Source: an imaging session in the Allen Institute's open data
# Visual cortex identifies a picture that the mouse ignores

This mouse earned water by licking whenever a flashing photograph was swapped for another. For seven of the eight photographs it reported 93% of the swaps. For the eighth it reported 23%, and usually ran on without braking. Yet excitatory cells in its primary visual cortex identified the neglected picture about as quickly and accurately as the others, and the circuit still signalled, if less strongly, that something had changed.

The same cells showed two other things worth knowing. A quarter of the picture-selective cells did their main work after the picture had gone, in the blank between flashes. And visual responses nearly halved when the mouse stopped to drink, then recovered just as it set off again.

## The circuit and the experiment

Primary visual cortex (V1) is the first cortical stage of vision. Its excitatory cells combine input from the thalamus with local excitation and inhibition, and pass the result to higher visual areas and subcortical targets. The 250 cells here lay 375 µm deep, nominally near the border of layers 4 and 5. They belonged to a four-month-old male, head-fixed on a running disc, and were imaged 31 times a second through the Allen Institute's two-photon microscope.

The cells carried GCaMP6s, a slow calcium indicator. "Activity" below means new fluorescence, after allowing for the decay of earlier signal and for the glow of the surrounding axons and dendrites, called the neuropil.

Each image appeared for 250 ms, followed by 500 ms of grey, and repeated until it changed. Licking too soon postponed the change. Occasionally a repeat was omitted. The images were fairly new to the mouse, which had met them in four earlier sessions. It ran for 83% of the hour, typically at about 40 cm/s. It worked steadily for 50 minutes and then largely gave up, reporting only 10 of the last 55 changes. Comparisons between images, and of licks to repeats, refer to those first 50 minutes.

Of the 250 cells, 102 (41%) were clearly selective: their best image reliably added at least 3% more fluorescence per flash than a typical image did. About a hundred more had reliable but tiny preferences, some of which may be leftover neuropil signal.

## 1. The ignored image is well represented

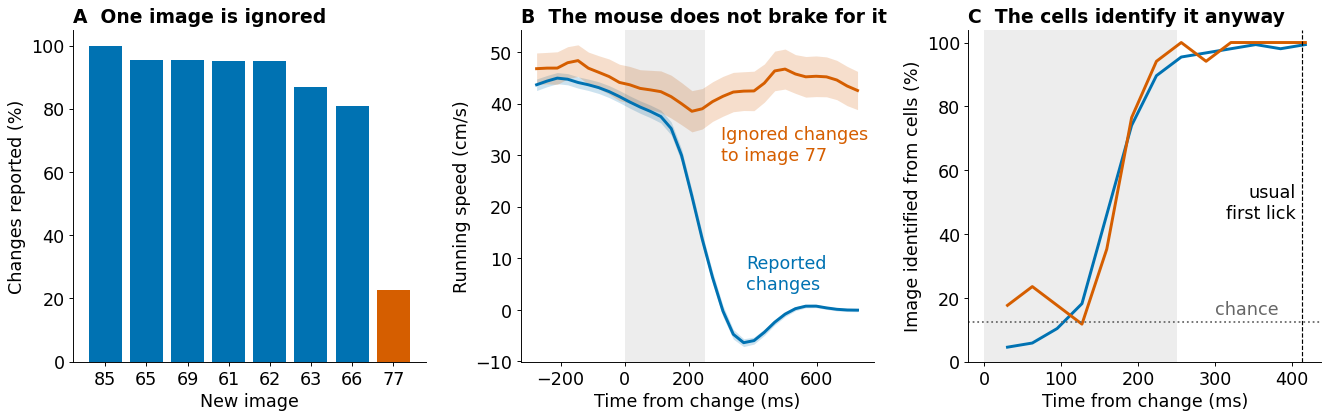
The mouse reported 139 of 150 changes to seven of the images, but only 5 of 22 changes to the one catalogued as image 77 (panel A), and one of those five licks came too early to be a response. The 17 failures were spread through the working period and followed all seven other images. They were not spells of drowsiness. Pupil size beforehand matched that before successful trials, the mouse was running at least as fast (panel B), and it caught the very next change 15 times out of 17.

The failure ran in one direction only. Changes away from image 77 were reported 21 times out of 23. The image also seemed to discourage licking in general: its repeats drew mistaken licks on 4% of flashes, against 15% for the others, although image 66 was equally low.

V1 had no shortage of cells for it. Twenty of the 102 selective cells preferred image 77, one of the largest shares. Only four preferred image 62, which the mouse reported 95% of the time.

The population also identified it on the very trials that the mouse let pass (panel C; shading marks the flash). By 190 ms after onset, the cells' activity gave the right image on 76% of ignored changes and 74% of reported ones, on held-out trials where chance is 12.5%. By 260 ms the figures were 17 of 17 and 95%.

So V1 did not lack information about which picture was present. Other work offers a reason why that might not be enough. Mice in this task detect some transitions more easily in one direction than the other, and a model that relies on synapses tiring with repetition partly reproduces the asymmetry (Hu and colleagues, PLoS Computational Biology, 2021). Such a circuit needs only a surge of fresh input, and never has to name the image.

## 2. A shared change signal is present too

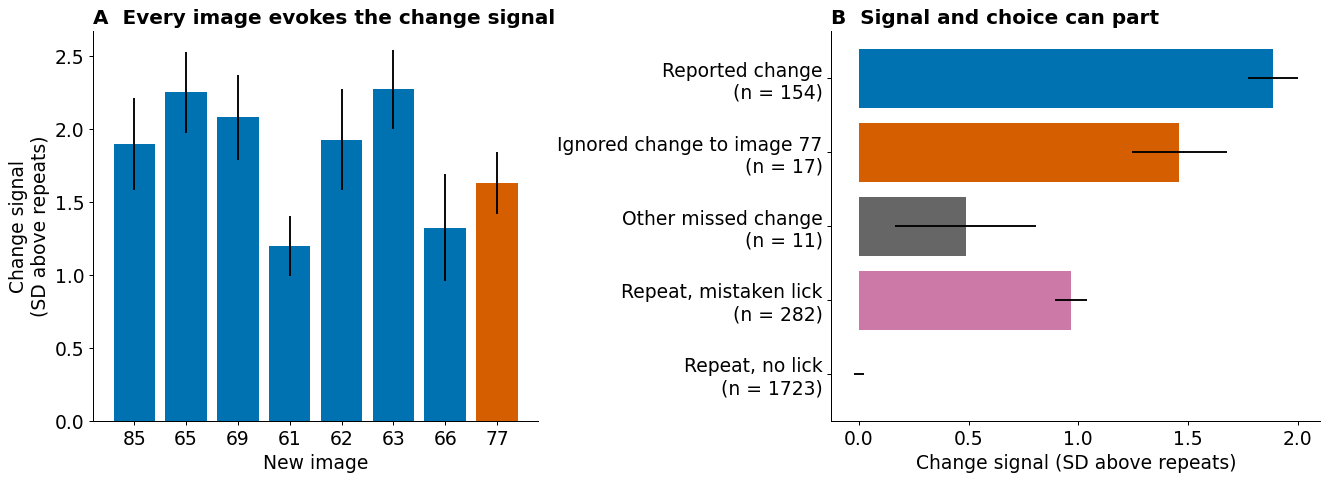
V1 did produce a surge. The neuropil brightened by 6.0% at a change and by 1.9% at a repeat. Strong responses gained little. Selective cells that fire during the flash responded to a newly arrived preferred image about 1.1 times as much as to its repeats, or 0.9 to 1.5 times depending on the allowance for decay and neuropil. Weak responses gained proportionally more: the 148 less selective cells together responded about 1.5 times as strongly to changes, as did the selective cells for their non-preferred images. Some of that contrast is expected, since cells that keep responding are more easily recognised as selective.

Between 160 and 360 ms after a change, 68 cells were more active than on repeats and 23 were less active, though both counts depend heavily on how much neuropil is subtracted. This pattern generalised across pictures: defined on any seven images, it appeared for the eighth (panel A). Call it the change signal. Its size is given in standard deviations (SD) of its fluctuation across repeats that drew no lick, and the error bars are standard errors.

Changes to image 77 evoked 1.6 SD, against 1.9 SD for the other images, a difference within the noise. Even the 17 ignored changes evoked 1.5 SD (panel B). The mouse neither braked nor licked on those trials, so the signal cannot be simply an echo of the act. It also survived allowance for neuropil, brain movement and eye movement. The 11 misses of other images reached only 0.5 SD, and the 45 misses after the mouse gave up about 0.6 SD. Those may be ordinary lapses in which the cortical signal itself was weak.

Some evidence does point to a sensory weakness for image 77. The extra neuropil response was 2.4% on ignored changes, half the 4.7% on reported ones and no more than on misses after the mouse gave up. Image 77 brightened the neuropil only 2.1 times as much at a change as at a repeat, the lowest ratio of the eight; the others ranged from 2.3 to 5.8. Across the images, the extra neuropil response tracked the mouse's success (rank correlation 0.80, from only eight points). The earliest part of the change signal, at 80–200 ms, was also smaller on ignored trials than on reported ones, 0.6 against 1.2 SD, a borderline difference. Against this, image 62 added even less neuropil signal in absolute terms and was almost always reported.

The likely source of the signal is release from adaptation: a new image reaches the cells through synapses that the previous image left rested. Why the mouse did not act on it is a guess. A weak surge may have met a downstream circuit that was reluctant to respond to this particular picture. The deciding input could also come from a part of the visual field that these cells do not cover.

## 3. The mouse commits early, and the cells give no advance warning

The first lick came a median of 413 ms after a change, but the decision showed much sooner. The mouse began braking at about 150 ms, and trials with earlier braking had earlier licks (rank correlation 0.66). At 160 ms the calcium signal identified the new image on only about half of reported changes. Calcium lags spikes, but the animal evidently acts on the first part of the visual response. Much of what looks like activity before the lick is already activity during movement.

Mistaken licks to repeated images show whether V1 drifts towards a decision beforehand. No such drift was detectable. The image, the time since the last lick, running and pupil size together ranked a flash that drew a lick above one that did not 69% of the time. Adding all 250 cells' activity in the preceding grey period left this at 69%.

Once the flash arrived, the cells did differ. On 282 repeats that drew a lick, the change signal reached up to 1.0 SD, about half its size on reported changes, and it was already 0.6 SD at 80–200 ms. Among repeats in the top fifth for this early signal, 26% drew a lick, against 6% in the bottom fifth.

It is tempting to conclude that V1 sometimes reports a change that never happened and that the mouse believes it. This session cannot establish that. The eye and the brain both shifted slightly as the mouse braked. Depending on how those movements and the neuropil were discounted, anything from most of the effect to almost none remained. A pattern defined only on missed changes, which are largely free of the braking movement, reached just 0.35 SD before mistaken licks. Feedback from the action probably contributes.

## 4. A quarter of the selective cells respond in the gap

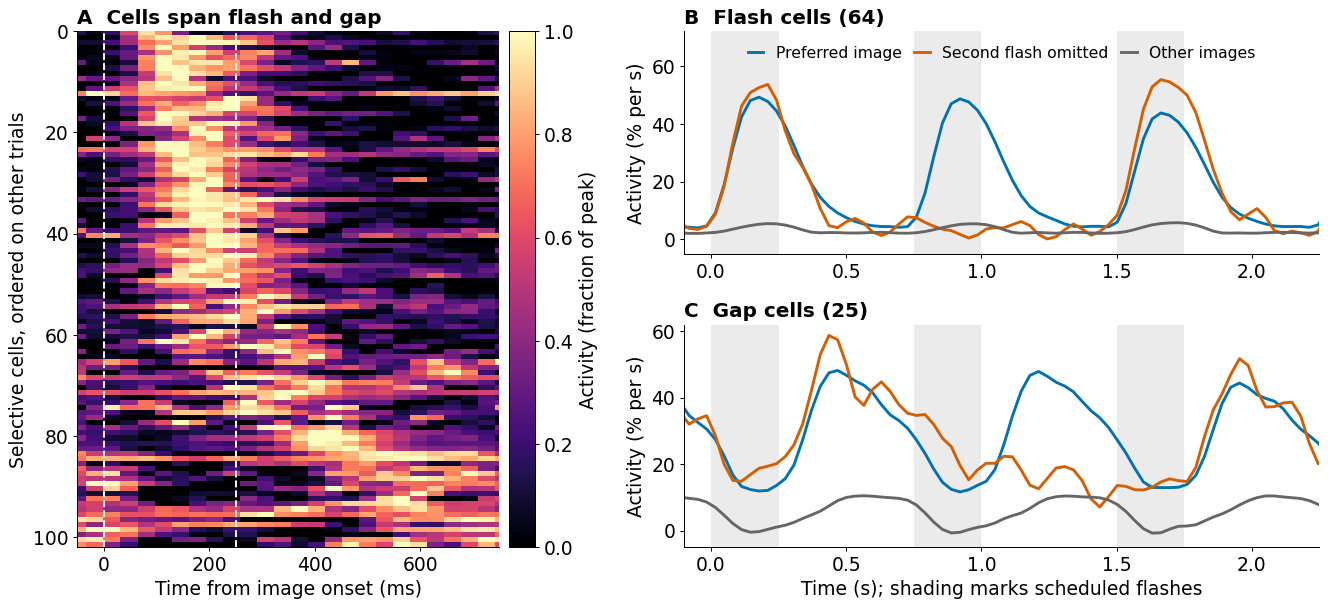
The selective cells were active in a repeatable order that covered most of the 750 ms cycle (panel A; dashed lines mark the flash). A cell's peak time in one half of the trials predicted its peak time in the other half, with a rank correlation of 0.77 and a median discrepancy of about 30 ms.

Sixty-four were flash cells, which consistently peaked before 360 ms and typically near 180 ms. Twenty-five were gap cells, which consistently peaked later, mostly between 400 and 700 ms, when the screen had been grey for 150 to 450 ms. The remaining 13 fell on different sides of the boundary in different trials.

Gap cells were not just slow to fade. In 18 of the 25, fluorescence climbed significantly during the grey period, and in nine it did so with no neuropil subtraction at all. They also distinguished the pictures. On held-out trials, their activity was about four times greater after their preferred image than after the others. Seven of the eight images had gap cells of their own, and seven cells preferred image 77.

V1 therefore carries an active trace of the last picture almost until the next arrives. Lingering stimulus information is known from V1 of anaesthetised cats (Nikolić and colleagues, PLoS Biology, 2009), whereas the modelling of this task favoured a memory held in synapses. The gap cells show that an active trace is available too, but not that the mouse uses it. Image 77, though rich in gap cells, was no better as a starting point for detecting a change: 91% of changes away from it were reported, against 93% of changes among the other seven.

The probable mechanism is an offset response. Removing a picture reverses its local contrasts, which should excite a different, equally specific set of cells. Rebound from inhibition may add to this.

## 5. Flashes seem to suppress some cells, and omissions evoke little

Gap cells behaved as if each flash pushed them down. During non-preferred images their activity fell towards zero, then recovered in the grey (panel C above, grey line). When a flash was omitted, 18 of the 25 were more active at that moment than when it was shown.

Across the whole population, 32 cells (13%) dimmed during the average repeated flash. All of this is fragile, because the neuropil brightens at the same moment: when little of it was subtracted, only three cells dimmed and the gap cells' dip disappeared. If the suppression is real, a simple explanation is that every image recruits broadly tuned inhibition, which holds these cells down until the image ends.

Neither group replayed the missing response when a flash was omitted (orange lines). Flash cells fell to a fifth of their usual activity or less, close to their level during non-preferred images. Gap cells tailed off without a second peak, so their timing follows the last real image and does not keep the beat. At most about 15 cells were more active during omissions than on the preceding flash, and several times as many were less active. The VIP class of inhibitory cells, by contrast, ramp up strongly during omissions of familiar images, though little for new ones (Garrett and colleagues, eLife, 2020).

After an omission, flash cells responded 10–15% more strongly to the returning image, as expected if a longer rest relieves adaptation. The mouse often treated that return as a change, licking on 41 of 90 occasions for seven of the images. For image 77 it licked on none of 11.

## 6. Responses halve during drinking and recover as running resumes

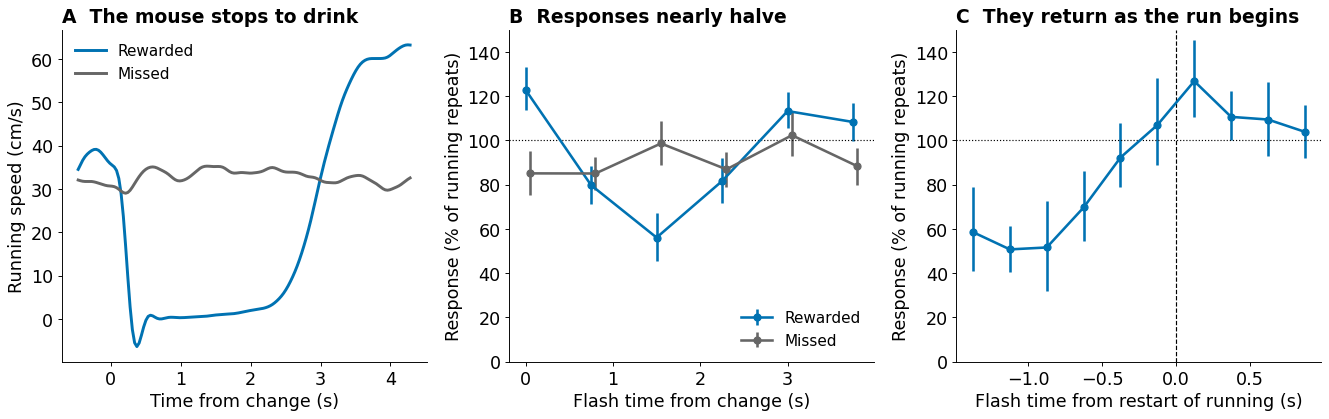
After a correct lick the mouse stood and drank, and it set off again about 2.7 s after the change. The images kept flashing throughout. Flash cells responded to their preferred image at 123% of their usual running level on the change itself, 80% on the next flash and 56% on the one after (panel B; bars are 95% intervals). That third flash evoked a reduced response in 57 of the 64 cells. Gap cells fell further, to 34%. The population identified the image on only 64% of those flashes, against 96% at the same point after a miss.

A decline over three flashes looks like adaptation, but adaptation does not explain this one. After missed changes, when the mouse kept running, responses stayed at about 85–100% of normal. After rewards, the response rebounded to 113% by the fifth flash, although the image was the same.

Recovery followed the animal's own timing (panel C). Flashes that began about a second before the wheel reached 5 cm/s evoked half the usual response. Those beginning 250–500 ms before it evoked 92%, and those just after it evoked 127%. Even the fourth flash alone gave 59% when the mouse was going to linger and 117% when it was leaving. Since each response takes a few hundred milliseconds to unfold, responsiveness returned at about the first steps. Licking ended at the same moment, so either event could be the trigger.

Water was not required. During the rare pauses without licking, mostly in the last ten minutes, flash cells responded at 66% of their running level (45 flashes). Nor did the cells simply follow speed. Responses varied only from 98% to 106% across speeds above 20 cm/s, and the brief brake of a mistaken lick did not lower them. The pupil narrowed by about 6% during drinking while the eye stayed open. The brain shifted sideways by only 2–3 µm, and a change of focus would be expected to brighten some cells as it dimmed others.

Locomotion is known to raise visual responses in V1, and it alters inhibition in ways that depend on context (Pakan and colleagues, eLife, 2016). What this session adds is the timing: responses take about a second to fall after the mouse stops and roughly half a second to return. A neuromodulatory signal tied to movement or arousal would fit, but none was measured.

## 7. The code lasts the hour although its contributors shift

Image preferences across the selective cells correlated at 0.70–0.77 between neighbouring quarter-hours, but at only 0.41 between the first and the last. About 30 of the 102 cells gained or lost at least threefold in their preferred response, where random divisions of the trials gave about five. Even so, the population pattern from the first quarter-hour still identified 82% of the images in the last.

This should not be read as plasticity. The tissue slid about 35 µm sideways during the task, which the imaging software corrected, and it may also have moved in depth. Changes in a cell's resting brightness predicted its change in response only weakly, so focus need not be the whole explanation. But the mouse changed as well. As it lost interest it ran more slowly, and its pupil widened by about 10%, so giving up did not mean dozing. The cells still identified the new image on 96% of the changes it missed in those last ten minutes.

## What this session shows

In one patch of one mouse's V1, information about the picture was nearly always available, whether the animal reported it, neglected one image or had stopped working. That information dipped sharply while the mouse stood drinking. A second signal, shared across images, marked change. It was strong when the mouse responded, perhaps partly because of the movement, and weak on most misses. Ignored changes to image 77 lay in between: nearly normal in the cells, halved in the neuropil. All of this is correlation, and that last result rests on 17 trials. Recording the targets of these cells while a mouse neglects such an image would show where a change registered in V1 stops leading to action.

